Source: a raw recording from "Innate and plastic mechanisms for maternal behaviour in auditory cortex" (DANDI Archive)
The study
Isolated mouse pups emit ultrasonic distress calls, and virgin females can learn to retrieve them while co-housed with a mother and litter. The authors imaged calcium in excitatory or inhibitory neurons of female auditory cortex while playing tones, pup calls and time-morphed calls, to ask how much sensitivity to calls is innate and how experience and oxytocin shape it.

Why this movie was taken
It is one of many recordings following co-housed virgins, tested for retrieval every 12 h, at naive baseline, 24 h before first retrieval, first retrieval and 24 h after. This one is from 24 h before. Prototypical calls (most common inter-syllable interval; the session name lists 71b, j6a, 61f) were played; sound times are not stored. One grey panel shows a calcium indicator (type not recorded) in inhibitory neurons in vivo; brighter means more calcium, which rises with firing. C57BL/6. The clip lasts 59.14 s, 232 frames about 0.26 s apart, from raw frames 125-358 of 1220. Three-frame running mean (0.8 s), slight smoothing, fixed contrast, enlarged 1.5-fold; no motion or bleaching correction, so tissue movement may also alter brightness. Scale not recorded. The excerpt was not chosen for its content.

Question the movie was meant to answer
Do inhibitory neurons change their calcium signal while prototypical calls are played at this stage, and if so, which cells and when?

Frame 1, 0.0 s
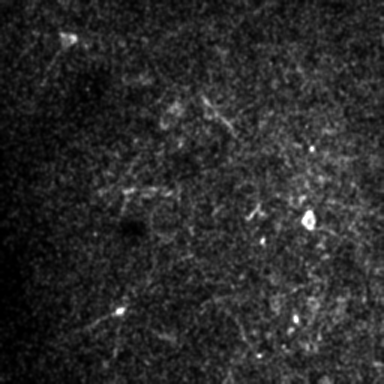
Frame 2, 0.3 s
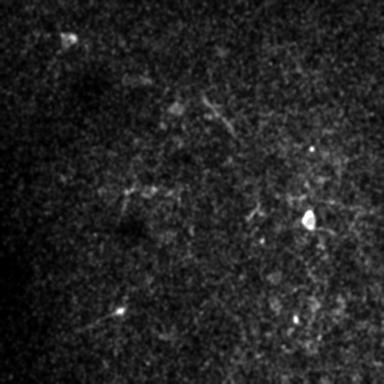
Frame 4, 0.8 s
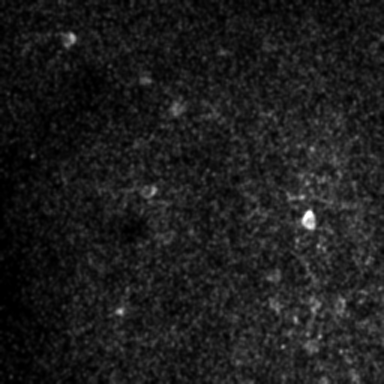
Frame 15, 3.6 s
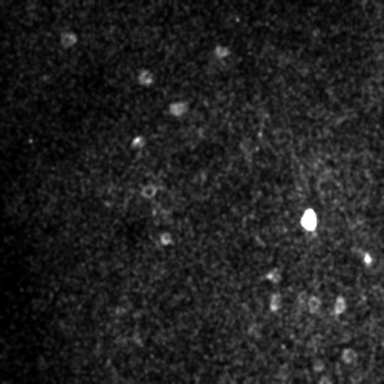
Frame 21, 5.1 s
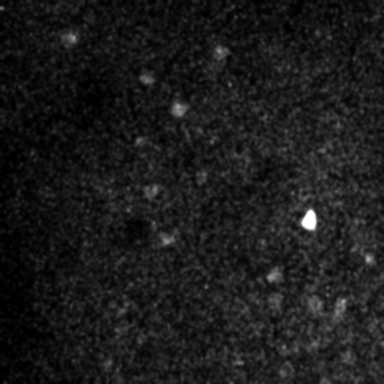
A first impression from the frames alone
Shared events may follow a hidden clock of about 10.2 s (about 40 frames), with one slot skipped and one filled by somata instead of neurites. Seen: neurite events peak near 10.0, 30.4 and 40.7 s, and the clip opens during the decay of another. Their onsets near 9.0, 29.5 and 39.6 s are followed by a bright-soma climb from 49.7 s, while the neurites stay dim. The final frames grow hazier as the next slot approaches. In the empty slot near 20 s only a small bright-soma shoulder appears. Established: cortical interneurons can respond to repeated sounds and also to arousal or movement. Inference: one regular driver, perhaps the sound trial, may reach different interneuron compartments or subtypes on different repeats. With so few events, and a somatic wave counted as a substitute, coincidence is quite possible.

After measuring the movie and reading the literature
Brain flashes fit a ten-second clock, probably playback
In one mouse's hearing cortex, fine branches of inhibitory neurons lit up together in three of five ten-second slots, probably because sounds were played then, though sound times are not stored and movement is not ruled out.

Three tests would settle this and none can be run: no sound times, no body video, and no access to all 1220 raw frames. Some that could be run were unfavourable: the clip's own clock is weak (p 0.21 for three events, 0.03 with the opening one), both call recordings from the other mouse show no grid, and the four other call movies together give only p 0.07.

What is seen: a mouse about to begin retrieving pups hears recorded calls while inhibitory neurons of her auditory cortex are imaged. In 3 of 5 full ten-second slots, fine neurites and background brighten together (raw onsets 162, 242, 281-282), and the opening decay fits a fourth event. The same neurites are silent at slots 200 and 320 (z 0.8 and 0.3 against 5.0-8.8). 

Why a clock is still likely: in a tone recording, 5 of 5 large events share one residue of a 20-frame grid (p 0.003), and the two other recordings of this mouse favour the phase fixed from this clip (p 0.05 and 0.10, joint 0.008). Recording lengths fit whole numbers of trials plus half a trial (inference). I put an external trial clock at 80%, with playback its natural cause, and mainly sound-evoked calcium at 60%. Movement, arousal or a brief axial shift remain: the kinetics are nearly symmetric and sounds evoke movement elsewhere (PMC9905016). A lateral shift or a uniform lamp step is unlikely.

The substitution by somata is not supported as a rule. Three of 14 somata rise in slot 320, but comparable waves occur off the grid, slot 320 reaches only the 95th percentile, and somata prefer another phase. The empty slot is real, but its cause is untested: a three-call cycle with one ineffective call fits, at p 0.20 by chance.

Could processing have made it? The three-frame mean spreads onsets by a frame and symmetrises kinetics but cannot create 40-frame spacing; display contrast and gamma were inverted for measurements from a check on. The 59 s excerpt holds five slots, so the count is an excerpting limit. One focal plane leaves axial movement open.

The nearest paper opened, PMC6901683, uses tones 6-10 s apart and corrects for tuned neuropil in auditory cortex. What remains new is small: inhibitory neurites in one clip of one mouse. The source paper could not be read; its abstract reports inhibitory call responses.

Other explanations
(a) Trial-locked movement or arousal as the main cause: about 20%. For: broad footprint; effective tone slots share much of one map (r 0.22-0.58); sounds evoke stereotyped movement (PMC9905016). Against: no lateral shift at the events. Untested: no body video.
(b) Brief axial shift bringing neurites into focus: about 15%. For: three somata lose local contrast at slot 160 (z -2.5 or lower in 275_275 and 314_304, -1.6 in 220_52); near-symmetric kinetics. Against: background up about 45-87% in the right half, dark vessel nearly flat, raw soma brightness mostly 0.9-1.1 (though 1.3 and 1.7 in one soma).
(c) Spontaneous events and coincidence, no clock: about 20%. For: p 0.21, no grid in NV25, p 0.07 overall. Against: tone movie, NV47 joint p 0.008.
(d) One driver switching from neurites to somata in slot 320: about 10%. For: 3 of 14 somata rise at 321-324. Against: 1 slot, 95th percentile, off-grid waves as large, wrong folded phase. Chance spontaneous wave is likelier. (a) and (b) are compatible with the clock.

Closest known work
Nearest opened: PMC6901683 (passages), two-photon imaging of mouse auditory cortex with tones 6-10 s apart and neuropil correction because processes may be tonally tuned: same trial scale and evoked background; differs in not being inhibitory cells or pup calls. PMC8387235 (opened, passages): same co-housing design, auditory cortex photometry and unit responses to played calls; no interneuron or neurite signal. PMC6338468 (opened, passages): field-wide neuropil events in striatal cholinergic interneurons preceding somatic ones; other region, not sound-locked. PMC9905016 (opened, passages): sound-evoked visual cortex activity explained by movement. PMC13321355 (opened, passages): c-Fos map of call responses. PMC4641469: abstract only. PMC7677212 and PMC6795264: tried, not open. Left as new: only that in one clip, inhibitory neurites responded in 3 of 5 slots of a probable trial grid; not found in the papers opened, but the source is unread.

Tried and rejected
Neurite template on 15981058 and 15981070: peaks under 10% of the main clip's; best phases 31 and 1; pooled p 0.09; not replication. Three-call cycle from map similarity: 160/280 r 0.42 but 120/240 r 0.26, no better than other pairs; order test p 0.20. Somatic 40-frame folding: phase 16, not the grid. Vector-strength scan: maximum at 38 frames in the main clip, 20 in the tone movie, other periods elsewhere. Fixed-phase test in the tone movie failed (p 0.35) because its peaks come about 2 frames after the grid line, against 4-5 for calls. Tone identity from maps: effective slots look alike. Lateral motion as cause rejected; axial motion not rejected. Kinetics could not separate calcium from axial shift.

